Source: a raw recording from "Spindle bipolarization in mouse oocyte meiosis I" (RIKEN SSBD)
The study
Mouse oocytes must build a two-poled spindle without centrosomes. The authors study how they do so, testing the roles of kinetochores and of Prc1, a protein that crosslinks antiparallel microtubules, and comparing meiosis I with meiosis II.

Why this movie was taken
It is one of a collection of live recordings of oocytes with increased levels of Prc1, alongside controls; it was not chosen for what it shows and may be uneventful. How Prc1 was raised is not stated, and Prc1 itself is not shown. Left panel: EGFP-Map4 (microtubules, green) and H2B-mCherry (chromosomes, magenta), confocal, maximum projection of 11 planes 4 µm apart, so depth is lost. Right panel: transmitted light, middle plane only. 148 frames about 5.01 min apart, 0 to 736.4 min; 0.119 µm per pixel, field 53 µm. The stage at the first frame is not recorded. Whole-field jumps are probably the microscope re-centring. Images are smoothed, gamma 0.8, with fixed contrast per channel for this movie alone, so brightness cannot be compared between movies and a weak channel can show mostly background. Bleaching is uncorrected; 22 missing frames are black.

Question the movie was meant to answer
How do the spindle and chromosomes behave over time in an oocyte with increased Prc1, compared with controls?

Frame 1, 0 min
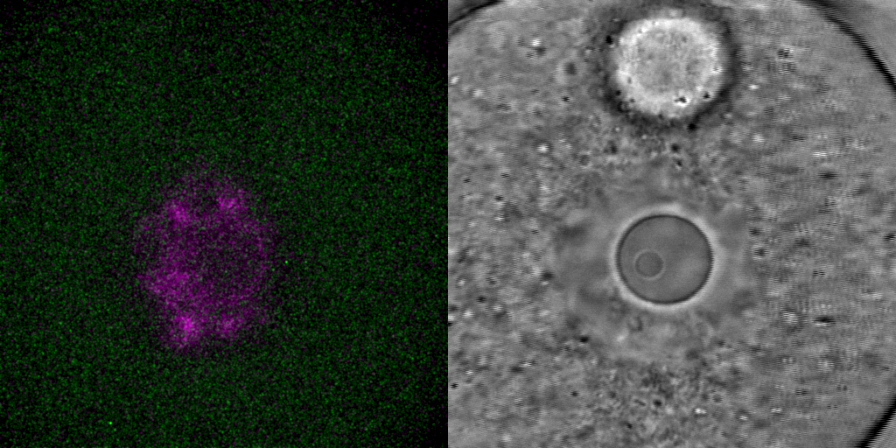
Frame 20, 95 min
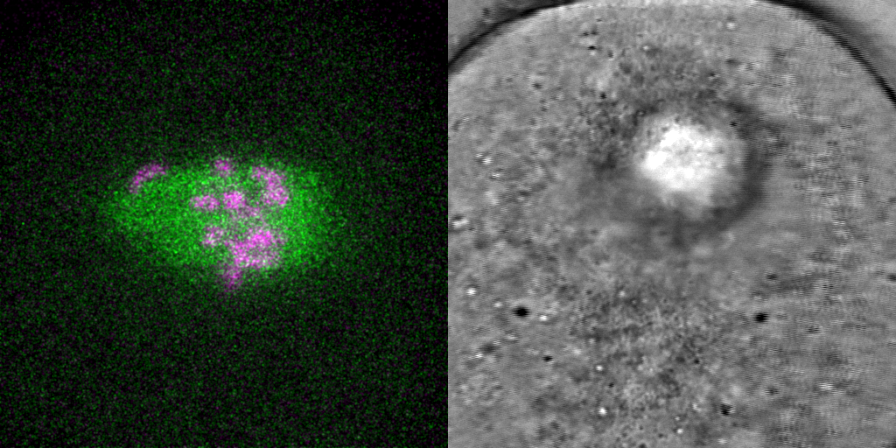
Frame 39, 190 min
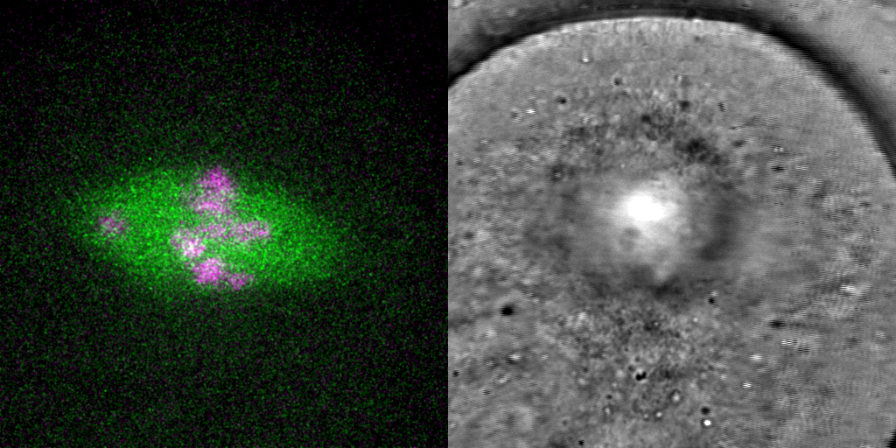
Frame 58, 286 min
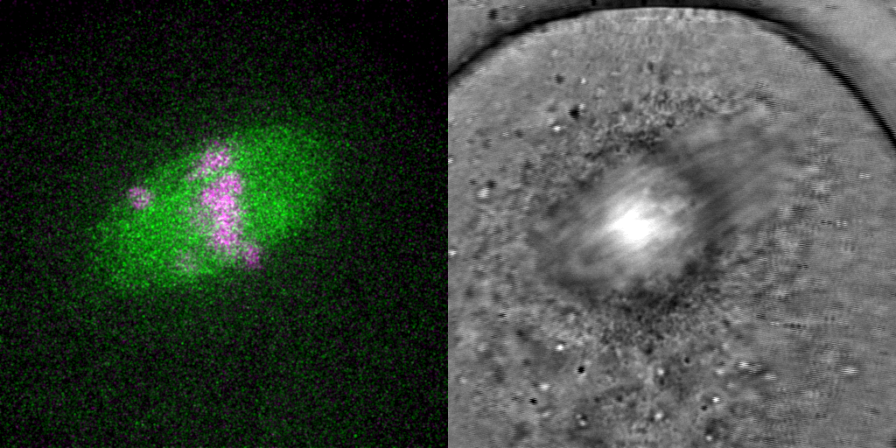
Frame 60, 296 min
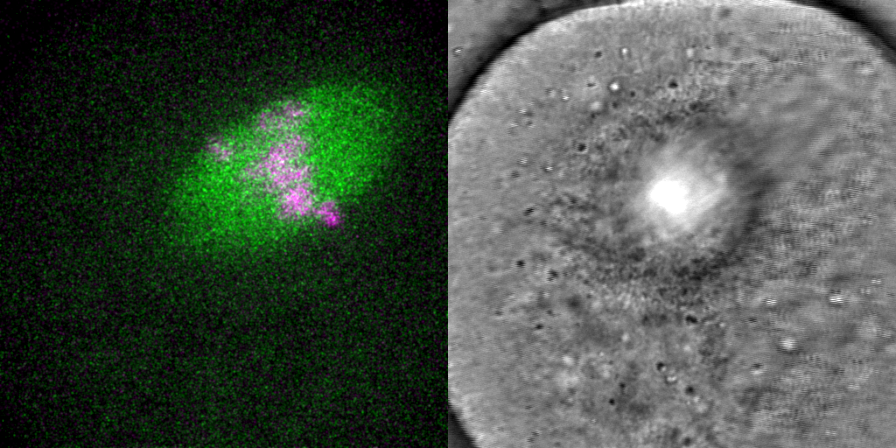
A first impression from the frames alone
The oil droplet converges on the spindle centre during assembly, then leaves past the inner pole. The notes record only the late separation. On the contact sheets, the projected distance between droplet and nucleolus or chromatin falls from about 23 um at 0 min to about 16 um at 20-40 min, 10-11 um at 60 min, 7 um at 95 min and 2-3 um at 190-230 min. It then rises to roughly 15 um at 411 min and about 25 um by 646-736 min. These are rough readings. The droplet defocuses while it overlies the spindle and sharpens again later, so it also seems to change depth relative to the imaging plane. An inert body about 14 um wide that gathers around the new spindle and is later left behind may report cytoplasmic flow or a centring force, like the gathering of organelles around the spindle. It could also press on the spindle and affect its orientation or shortening. Rolling of the oocyte, or a focus that follows the spindle, could mimic the approach.

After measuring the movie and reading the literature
Injected oil droplet drifts inward, spindle then leaves
In both egg cells examined, an oil droplet drifted from the edge towards the middle while the division spindle formed, and the two parted when the spindle moved to the edge; centring of such droplets at this stage was already reported in 2020.

What cannot be tested comes first. Depth is lost, actin was not inhibited and no droplet-free oocyte is available, so the cause and any effect on the spindle stay open.

Mouse oocytes form the meiosis I spindle near the cell centre and carry it to the cortex. Both oocytes examined also hold an oil droplet about 14 µm wide, probably left by microinjection (inference). In 2 of 2, droplet and chromatin approach in projection and then part: 24.0 to 1.6 to 26 µm with raised Prc1, and 14.3 to 1.1 to 16.4 µm in the control.

The stage re-centres, so I measured against a circle fitted to the oocyte rim. The main droplet goes from 22 to about 8 µm from the cell centre; the control droplet goes from 13 to about 7 µm. Changing the circle radius shifts values by about 2 µm and keeps the trends. Part of the main approach is chromatin moving towards the droplet. The parting is mostly spindle migration.

Could projection have produced it? Partly. Closest approach is in projection: the droplet is defocused there and would be expected to lie over or under the 15 µm wide spindle. The drop from 24 to 11-12 µm occurs with the droplet mostly sharp, so rolling alone is unlikely. The later steps may include rolling. Focus is a weak gauge: it tracks separation in the main movie but not in the control.

The nearest paper is Colin and colleagues (PMC7054987). Oil droplets centred in 11 of 12 oocytes in meiosis I while the spindle left, at 0.024 µm/min, and did not move when actin was dismantled. The control speed of 0.022 agrees. After its spindle left, the control droplet lay 0.3-5.8 µm from the centre in 11 selected frames.

Several measurements go against simple centring. The main droplet is faster, begins before nuclear breakdown, stalls 7-8 µm off centre, then retreats to 13 µm. The control droplet is slower at first and ends 9-10 µm off centre. Lasting centring is thus seen in neither oocyte, and I give the explanation about 75%.

The retreat opposite to the spindle is the only possible new item. It is 1 of 2 oocytes; the control did otherwise, so I lower it to 8%. The source-paper passages returned by word search do not treat the droplet. The finding is an ordinary case of a known process, and a caution that injected droplets can overlie the spindle.

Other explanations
1. Rolling of the oocyte or focus following the spindle, droplet fixed in the cell (about 12% as main cause). Against: a rigid roll keeps 3D distance; the droplet is fairly sharp both at 24 µm and at 11-12 µm separation, so true distance very probably fell; later, droplet and chromatin turn opposite ways about the cell centre (84 to 134 and 92 to 28 degrees). For: no 3D data; the abrupt loss of focus between 60 and 75 min, and the projected 11 to 2 µm phase, could include rolling or a refocus.
2. Attraction to the spindle (about 7%). For: in the main movie chromatin and droplet approach each other, each moving roughly 8-9 µm by 95 min. Against: control chromatin hardly moves; centring occurs in prophase I without a spindle; the control droplet reaches the cell centre after the spindle has left.
3. Sinking or floating of oil (about 6%). It may explain depth changes, but not in-plane movement to the centre.
4. Droplet pressing on, turning or shortening the spindle: cannot tell. Main spindle length falls from 30.7 to about 25.5 µm, with raised Prc1 and no droplet-free comparison.

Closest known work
PMC7054987 (opened by passages, with the whole meiosis I section): same cell and stage; injected oil droplets centre in meiosis I while the spindle leaves for the cortex; distance to centre, speed and a Cytochalasin D block are given. Differs: Fluorinert droplets, distance to cell centre and not to the spindle, no spindle or chromatin marker in the passages read, no late retreat described there. Left as new: only the droplet-to-spindle distance and one retreat. PMC6959240 (opened by passages): actin pushing against mitochondria moves the spindle; cytoplasmic streaming later; no droplet. PMC6168559 and PMC4966953 (abstracts only): later spindle migration; streaming in mouse oocytes.

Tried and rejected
Hough circles picked texture in defocused frames, so they were used only for sharp late control frames with vote 0.5 or more and radius 54-66 px, a selected subset. Disc-filter detection fails in the control after about frame 86 and near 700 min in the main movie. In-plane rolling is rejected by opposite turning. Stage re-centring is removed by measuring against the rim. Focus as a simple depth gauge is rejected: the correlation fails in the control, and in the main movie the droplet is sharp at 11-14 µm early but defocused at 10-15 µm later. A Prc1 effect is not needed, since the control shows the sequence. My first statement that the control could not be tracked after 426 min is replaced by a check.

